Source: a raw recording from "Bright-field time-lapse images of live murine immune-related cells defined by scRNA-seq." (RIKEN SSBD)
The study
The depositors filmed single live mouse cells, then isolated each with an automated cell picker and assigned its type by single-cell RNA sequencing. One set covers three cell lines (T cell, leukemia, hematopoietic progenitor), apparently imaged as a mixture (inferred from the file name); another covers primary blood mononuclear cells.

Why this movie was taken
It is one of many recordings in a collection pairing live-cell appearance with sequencing-defined type, not chosen for any event. The target cell was typed as leukemia line; any other cell in view is of unknown type, and no label marks the target. Greyscale bright field, Nikon Ti2-E inverted microscope, 20x objective, one focal plane. Brightness is optical contrast and depends on focus; there is no reporter. 30 frames, 1 min apart, 0 to 29 min. The field is a 32 x 32 µm crop, enlarged 4x to 400 x 400 px (0.08 µm per pixel), with fixed contrast. The crop appears to be re-centred in each frame (inferred), so travel across the dish cannot be read from position and neighbours may shift or leave view. No treatment or control is recorded; medium, temperature and substrate are unknown.

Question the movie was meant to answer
What do the shape, outline, internal texture and any cell contacts of a live leukemia-line cell look like over 29 min, and do they change?

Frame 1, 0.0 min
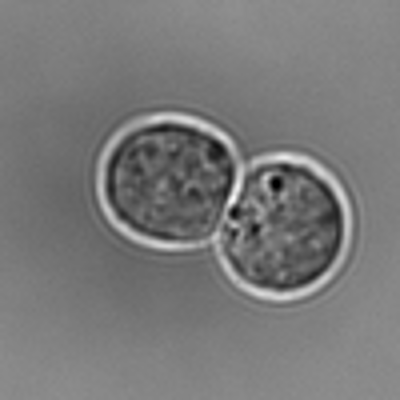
Two round blood-lineage cells, each about 11 µm across, are pressed together. One is presumably the cell typed as leukemia line, but nothing marks which, and its partner could be a leukemia, T or progenitor cell. Suspension-grown blood cells generally stay round because cortical actomyosin and membrane tension resist spreading; when they move or probe a neighbour, local actin assembly or cortical weakening pushes out protrusions or blebs. With no reporter, the movie tests only whether shape, contents and contact hold steady over half an hour.

Both cells look intact and quiescent at the surface, with smooth, continuous outlines and no blebs, uropod or lamellipodium. They share a flattened interface roughly 6 µm long, and each remains bounded along it, so this is a true apposition that deforms both cortices slightly. It could be adhesion after a chance meeting, or sister cells that have not separated after division; their similar size fits the second, but no midbody is evident.

Their interiors differ. One cell has fairly even, fine texture, whereas the other carries several compact, strongly refracting granules, most of them gathered near the contact, probably lipid droplets or lysosomes. Whether that clustering reflects organelle polarization toward the partner or simply chance cannot be told from one frame.

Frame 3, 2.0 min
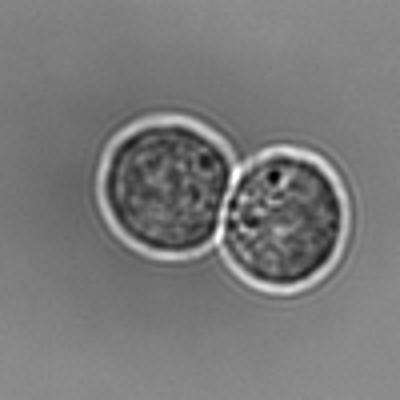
The two cells stay adhered while their cortices settle into a more balanced contact. At 0 min the even-textured cell was slightly oval and bulged toward its partner along part of the interface. By 2 min it is nearly round and the boundary has straightened, without a clear change in its roughly 6 µm length. A straight interface is what two cells of similar internal pressure and cortical tension would form, so the more oval cell probably relaxed or re-tensioned its actomyosin cortex. A slight roll of the pair, tilting the contact upright, could also straighten it, and the cells have pivoted a little around each other.

The granular cell keeps its granules beside the contact. They shift by less than about a micron while the finer cytoplasmic texture rearranges, so the cluster is not a momentary coincidence, perhaps because the granules are held in one cytoplasmic region. Its persistence alone does not show polarization toward the partner. Neither cell blebs or spreads.

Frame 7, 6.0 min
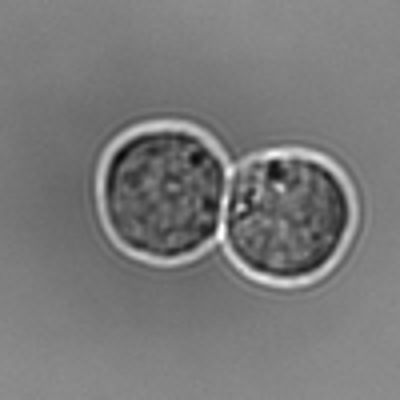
The pair holds a stable adhesion while both cortices keep fluctuating: the contact stays about 5.5 µm long and never opens or zips up further. The less granular cell becomes oval again at 4 to 5 min and rounds up by 6 min, so the rounding I read earlier as settling was probably one swing of a reversible shape fluctuation. Its partner ends slightly broader away from the contact, without blebs or protrusions. Uneven actomyosin tension could cause this, as could slight rolling of the cells.

In the granular cell, the granules near the contact reshuffle minute by minute but remain on that side, while its large upper granule fades at 5 min and a similar body appears nearer the cortex at 6 min. That fits organelles moving through the focal plane by cytoskeletal transport, diffusion or cell rotation, rather than being lost. The partner also carries a roughly 1 µm inclusion, perhaps a vacuole or lipid droplet, so "even-textured" overstated the difference.

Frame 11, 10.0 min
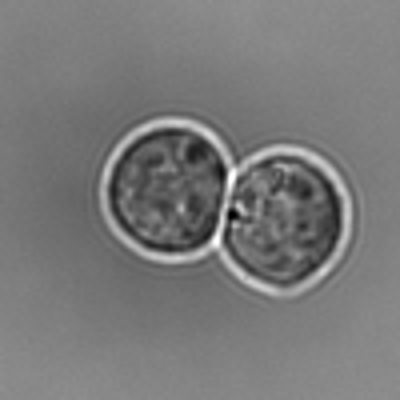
Both cells keep reshaping their cortices while the adhesion between them holds, with the contact staying about 5.5 to 6 µm long. The less granular cell carries a blunt corner on the flank facing away from its inclusion at 7 and 8 min, several microns from the contact, bulges on its far side at 9 min and is round again by 10 min. The granular cell flattens briefly at 7 min, then pushes out a shallow corner away from the contact at 10 min. Such short-lived, shifting bulges probably reflect local changes in actomyosin tension rather than a sustained polarity axis, though rolling could contribute. No bleb detaches from the cytoplasm's outline and no lamellipodium forms.

In the granular cell, the large cortical granule persists to 9 min, then drops from view at 10 min as a compact granule appears sharply at the contact. A fainter body was already there at 9 min, so a granule coming into focus is likelier than a 5 µm run in one minute, but motor transport remains possible. The partner's inclusion looks broader and softer, consistent with defocus or vacuole swelling.

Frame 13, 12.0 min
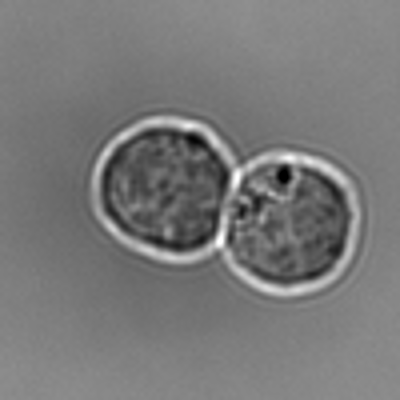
The granular cell resolves its corner within a minute and is nearly round at 11 and 12 min, so that bulge was another brief cortical fluctuation. Shape change now passes to its partner, which becomes oval and angular, with a shoulder near the contact and flattened flanks. The partner's inclusion lies directly beneath that shoulder, after moving about 1 µm to the cortex. Cytoplasm flowing into a locally weaker cortex could have carried it there, though rolling remains possible. The adhesion holds at about 5.5 µm.

In the granular cell, a large granule is sharp again near the cortex at 11 and 12 min, while the one at the contact is lost from view. The blurred body near the cortex at 10 min was probably this granule defocused, favouring focal-plane shifts over a run to the contact and back.

The other granules now crowd a wedge facing the partner, beside a smoother region that may be the nucleus. A large nucleus confining organelles there could explain the clustering without polarization toward the partner.

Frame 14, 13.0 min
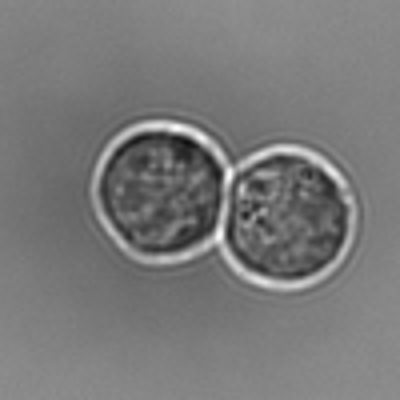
The less granular cell loses its shoulder within a minute and is rounder at 13 min, so this bulge too was a reversible cortical fluctuation with no lasting polarity axis. Its inclusion now looks softer and sits slightly inward from the cortex, as expected if cytoplasm drew back when the cortex re-tensioned, though defocus could give the same appearance. The granular cell stays close to circular, so it does not take over the deformation its partner gives up. The adhesion holds at about 5.5 µm, within its earlier variation.

In the granular cell, the large cortical granule is no longer sharp, and a smaller, fainter body lies about 2 µm farther from the contact. It may be the same granule moved or defocused. Texture changes in both cells at once, so a focal shift probably contributes. The smaller granules still crowd the contact side, but the smooth region's edge is less distinct, leaving its identity as nucleus unconfirmed.

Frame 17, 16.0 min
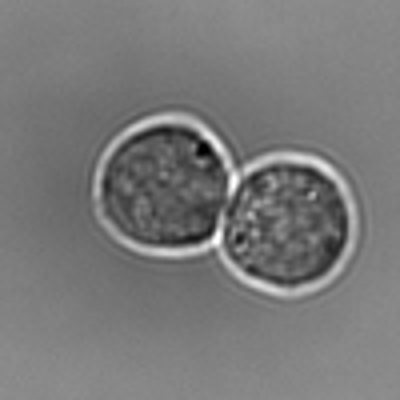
The less granular cell holds its inclusion against the flank near the contact at 14, 15 and 16 min, and that flank is flattened throughout. The cell is already oval at 14 and 15 min, and at 16 min the inclusion is compact and sharp beneath a renewed blunt shoulder. The inclusion also lay at the cortex when this side was angular at 12 min and sat inward only when the cell rounded at 13 min. The flank therefore probably comes in to meet an inclusion that moves little, which weakens my idea that cytoplasm carried it out and back; defocus or rolling could also explain its softening.

The granular cell lengthens away from its partner at 14 min, draws that end into a blunt corner at 15 min and rounds up by 16 min, another reversible fluctuation, probably of cortical tension. Its granules loosen from a tight cluster into a band beside the contact but do not cross the cell. The adhesion holds at about 5.5 µm. Its boundary fades midway at 16 min, which probably reflects a tilted interface and is not evidence of fusion.

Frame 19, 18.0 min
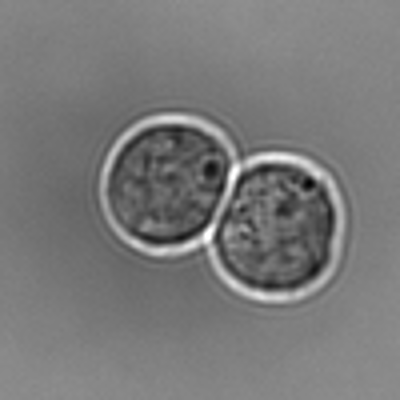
The two cells remain separate and adhered: the boundary that faded at 16 min is continuous again at 17 and 18 min, supporting a tilted interface over fusion. The contact measures about 6 µm, the long end of its range, so nothing yet weakens the adhesion while both cortices keep fluctuating. The less granular cell draws its far side into a blunt corner at 17 min and is nearly round by 18 min. Its partner, round at 17 min, then flattens and slightly indents opposite the contact, making a shoulder beside its large granule. Brief, alternating changes still fit local actomyosin tension, with some rolling.

The less granular cell's inclusion stays near the cortex at 17 min, then shifts about 2.5 µm toward the contact by 18 min, so it is not fixed to one stretch of cortex. Transport or cell rotation could carry it.

In the granular cell, a bright spot becomes a faint ring and then a dark body in nearly the same place, probably one granule passing through focus. Smaller granules remain on the contact side.

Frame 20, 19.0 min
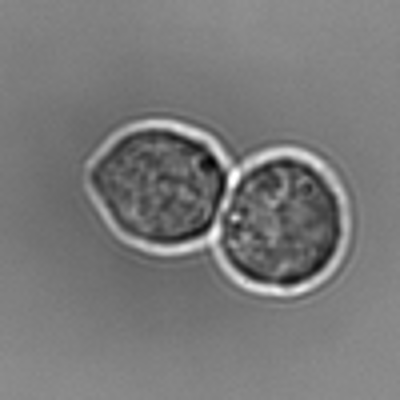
The less granular cell makes its strongest shape change so far. Within a minute it goes from nearly round to lemon-shaped, drawing the side opposite its partner into a blunt point while its flanks flatten, and it lengthens by about 1 µm along the axis of the pair. Uneven actomyosin contraction could squeeze the flanks and push cytoplasm into a weaker pole, although local actin assembly or rolling could also contribute. Earlier far-side bulges at 9 and 17 min hint at a recurrent weak site, but all have been brief.

The inclusion moves less than 1 µm and now touches the cortex mainly because the flattened flank has come in to meet it, so its distance from the surface is a poor measure of transport.

The granular cell loses its indentation and rounds up. Its large granule fades to a faint ring almost in place, probably defocused, as a bright granule sharpens beside the contact. The adhesion holds, slightly shorter at about 5 µm, still within its earlier range.

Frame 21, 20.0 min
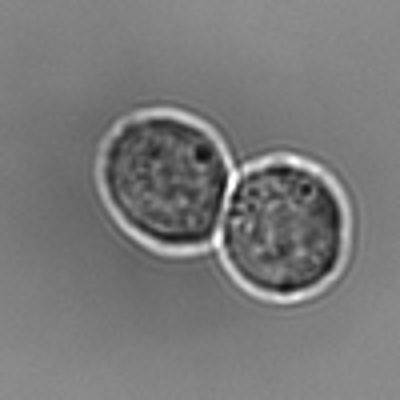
The less granular cell gives up its point within a minute but does not return to round: it becomes a smooth oval just as elongated as before, about 11.5 by 10 µm, with its long axis turned by roughly 40 degrees, oblique to the pair. The sharp pole was therefore brief, while the underlying asymmetry moved. This would follow if the cortex squeezing the flanks relaxed and tension rose elsewhere, pushing cytoplasm toward a new side. A protrusion driven by local actin assembly and then withdrawn, or rolling, could look similar. The inclusion moves less than 1 µm, yet cytoplasm now separates it from the cortex because the flank has moved outward, supporting the reading at 19 min.

The granular cell's flank beside the contact flattens and dips slightly, leaving a shallow shoulder. Both cells are now out of round, though nothing shows they are coupled. Its large granule darkens where the faint ring was, which favours refocusing, and small granules still lie on the contact side. The adhesion holds at about 5.5 µm, with a straight, continuous boundary.

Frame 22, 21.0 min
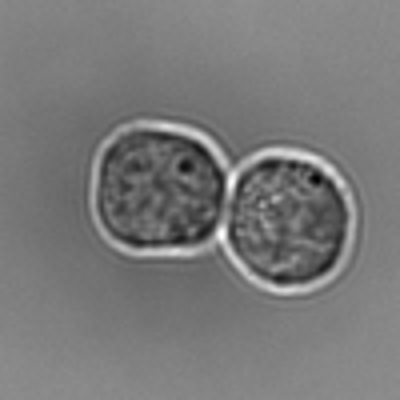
The two cells round away from the edges of their contact, so the adhesion shortens to about 4.7 µm, at or just below its earlier range. Both outlines curve in more sharply there, the granular cell's dip and shoulder are gone, and the notches between the cells deepen. Cortical tension rising against a fixed adhesion strength could peel the margins slightly, but a tilted interface could look the same, as the boundary is again dim midway. One frame does not establish detachment.

The less granular cell turns from an oval into a blunt, rounded square about 11 µm across, with flattened sides and no pole, so tension is probably uneven at several cortical sites. Its inclusion shifts about 1 µm inward relative to the cell, so this time its gap from the cortex widens partly by its own movement or by rolling.

In the granular cell, the large granule stays in its region, now touching the cortex. The dark granules beside the contact give way to finer, brighter texture, more likely from refocusing or rolling than dispersal.

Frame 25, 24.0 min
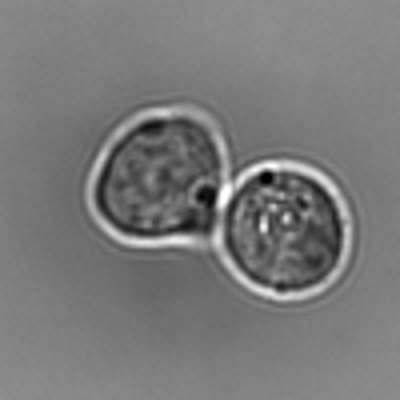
The less granular cell now deforms more strongly than before, and this time the asymmetry builds over several minutes while its adhesion shrinks. One flank draws in toward the contact at 22 min, leaving a blunt far corner at 23 min, and by 24 min the cell is heart-shaped, with a lobe overhanging its partner and a shallow dip at the opposite contact margin. Local actomyosin contraction could narrow that flank and push cytoplasm into the lobe, although actin-driven extension or rolling is possible. No detached bleb or thin lamellipodium is evident.

The contact does not recover from its shortening at 21 min: it falls from about 4.9 µm then to about 4.2 µm at 24 min, so slow peeling of the margins is more likely than a passing tilt. In other animal cells, contact size follows the balance of cortical tension and adhesion (PMC3722483), and rising tension here would act in that direction.

The inclusion moves mostly between 22 and 23 min and ends beside the contact, probably through cytoplasmic flow, transport or rolling.

The granular cell rounds up. Its large granule fades at 23 min, and a dark one appears at the cortex about 4 µm away at 24 min, probably a different granule entering focus. Its small bright granules now lie near the cell centre rather than against the contact, which argues against lasting polarization toward the partner, though the cell may have rolled.

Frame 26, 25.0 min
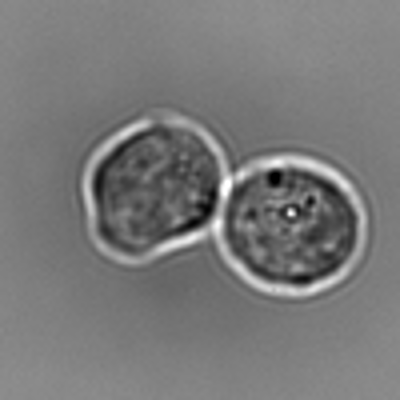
The less granular cell relocates its deformation instead of deepening it: the lobe overhanging its partner draws back as a broad bulge forms on the far side, across the opposite flank. The shallow dip beside the contact lengthens into an indented flank, and a second slight dip appears on the far surface. Contraction at these sites could push cytoplasm into the bulge, although rolling could also reposition it. The asymmetry that built from 22 min therefore did not become a stable axis.

The granular cell also changes from nearly round to oval, lengthening by almost 1 µm away from its partner. Both cells now deform together, weakening the alternation I noted earlier. The granular cell's large granule stays at the cortex and a central one sharpens, so this cell has not rolled far.

The partner's inclusion blurs into a dark band along the indented flank, so its movement is uncertain. The adhesion keeps shrinking, to about 4 µm, the fifth minute in a row that it has lost length, and the cell centres are now about 1 µm farther apart than at 20 min.

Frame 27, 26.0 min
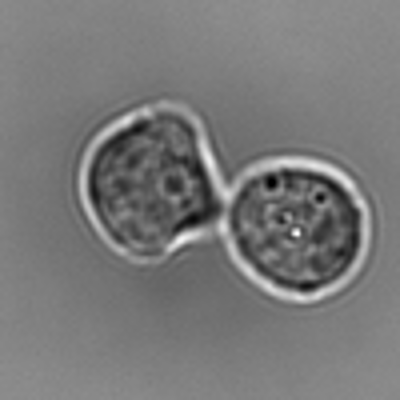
The less granular cell now narrows toward its adhesion, and the contact drops from about 4 to 2.5 µm, the steepest step yet in a shrinkage under way since 21 min. The flank that bulged smoothly beside the contact at 25 min is drawn in and slightly concave, while the opposite indentation deepens, leaving a tapered neck between two rounded shoulders. Actomyosin contraction on both flanks could squeeze cytoplasm out of the neck and into the shoulders. The main cell bodies also sit about 0.8 µm farther apart than a minute ago and 2 µm farther than at 20 min, so the cell may be pulling away while remaining anchored. A uropod-like tail is possible, but nothing here shows directed crawling. The neck's blurred margin means the contact could be wider in another plane, and detachment has not occurred.

The granular cell stays oval and its cortical granule barely moves, so rolling of this partner does not explain the neck. In the less granular cell, a dark, pale-rimmed body about 2 µm across appears near the neck, probably its inclusion or another vacuole coming into focus.

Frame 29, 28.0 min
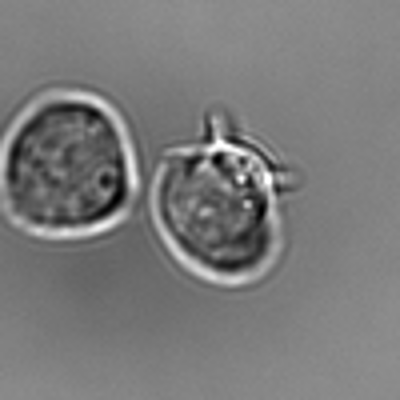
The pair separates. At 27 min the less granular cell still holds on through a blurred neck of about 1.5 to 2.5 µm while its body lengthens across the pair's axis. By 28 min about 1 µm of medium lies between the cells, with no visible tether. This completes the shrinkage of the contact since 21 min: probably contraction, or pulling by the deforming cell, reduced the contact until its remaining adhesions failed. The freed cell fills out its concave flanks, keeping a blunt corner and a dark inclusion facing its former partner.

The granular cell changes far more abruptly. Within a minute its smooth outline flattens on one side, and two stubs about 2 µm long flank a strongly refracting arc away from the gap, with bright granules gathered beneath. Leukemia-line cells recorded separately in this collection put out very similar single or paired stubs and change or lose them within a minute, so this is probably the cell's own protrusive activity, likely actin-driven, rather than debris landing on it. Whether the protrusions helped pull the pair apart or followed its release cannot be told at one frame per minute. The rest of its outline remains intact, so lysis is not evident.

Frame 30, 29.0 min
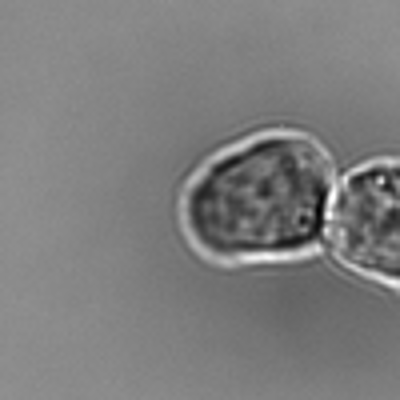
The pair appears to rejoin, so the separation I reported at 28 min was at most brief. The cell with the dark, pale-rimmed inclusion beside its former contact face matches the less granular cell, and that face now abuts a granule-rich neighbour along roughly 4 to 5 µm. The neighbour is probably the same partner, but it is cut off by the crop, so another cell cannot be excluded. Closing a 1 µm gap within a minute could reflect an unseen membrane tether pulling back, cell extension, or flow pushing sticky surfaces together. In cadherin-based contacts, cells often stay joined by membrane tethers after they separate (PMC3722483), but none is visible here.

The less granular cell lengthens to about 12.5 µm toward the contact, with flattened flanks and a narrower far end. Cortical contraction along the flanks, or pulling by the adhesion, could produce this. Both outlines remain bounded, so fusion is not indicated.

The neighbour shows no stub in its visible part. If it is the granular cell, its stubs were probably short-lived protrusions that have retracted, as in other leukemia-line cells of this collection, although rotation or cropping could hide them.

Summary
Round blood cells keep their shape through cortical tension and pressure, and a contact lasts while adhesion withstands the forces pulling it apart. Here two cells, each about 11 µm across, stayed adhered along roughly 5 to 6 µm until 20 min while both reshaped. Until 18 min, shoulders and corners mostly vanished within a minute or two, probably reflecting local actomyosin fluctuations, with some rolling. From 19 min the less granular cell deformed more strongly and did not return to round while attached: pointed at 19 min, oblique oval at 20 min, heart-shaped at 24 min. From 21 min the contact shrank every minute, from about 5 µm to 4 µm at 25 min, 2.5 µm at 26 min and a blurred neck of 1.5 to 2.5 µm at 27 min, as the cell centres moved about 2 µm apart. A gap of about 1 µm opened at 28 min, while the granular cell abruptly showed two stubs, probably protrusions. At 29 min the less granular cell was elongated and again abutted a neighbour, probably the same partner. Outlines stayed bounded, giving no sign of fusion or lysis.

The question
The movie answers this partly. If either paired cell is the leukemia-line target, it is intact, about 11 µm across and mostly round for the first 18 min, with a continuous outline, granules or an inclusion, and a long-lasting contact. Shape does change: mildly at 0 to 18 min, strongly from 19 min, with progressive loss of contact from 21 min, apparent separation at 28 min and contact again at 29 min. Texture changes throughout, but a single focal plane cannot separate organelle movement from defocus or rolling. The target is unmarked: the crop follows the pair until 27 min, centres on the granular cell at 28 min and on neither at 29 min. Three other leukemia-line recordings from this collection show stubs or strong reshaping within minutes, whereas one progenitor and one T-cell recording stay mostly round. That makes the late behaviour compatible with leukemia-line cells, but so few examples cannot type either cell here.

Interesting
1. The contact shrank steadily for seven minutes, opened, and apparently re-formed within a minute (21 to 29 min). Gradual peeling fits rising cortical tension or pulling against limited adhesion; a tether or sticky surfaces could allow re-forming. I am confident of the shrinkage, less so of complete separation, and unsure of the neighbour's identity. Membrane dye, z-stacks, faster imaging and a wider crop would test it.

2. The less granular cell moved from brief fluctuations to strong, sustained deformation at 19 min, two minutes before its contact began to shrink. Rising contractility or the start of motility could explain this; the order is clear, its cause is not. Myosin and F-actin reporters, with and without myosin inhibition, would test it, alongside light-exposure controls.

3. The granular cell's small granules stayed clearly on the contact side until about 16 min, less so to 20 min, and were no longer gathered there as the contact shrank; at 28 min bright granules lay beneath the stubs, away from the partner. This could be polarization that was lost, exclusion by the nucleus, or rolling; I am moderately sure of the shift and unsure of its meaning. Lysosome, lipid, centrosome and nuclear dyes, comparing paired with solitary cells in three dimensions, would distinguish them.

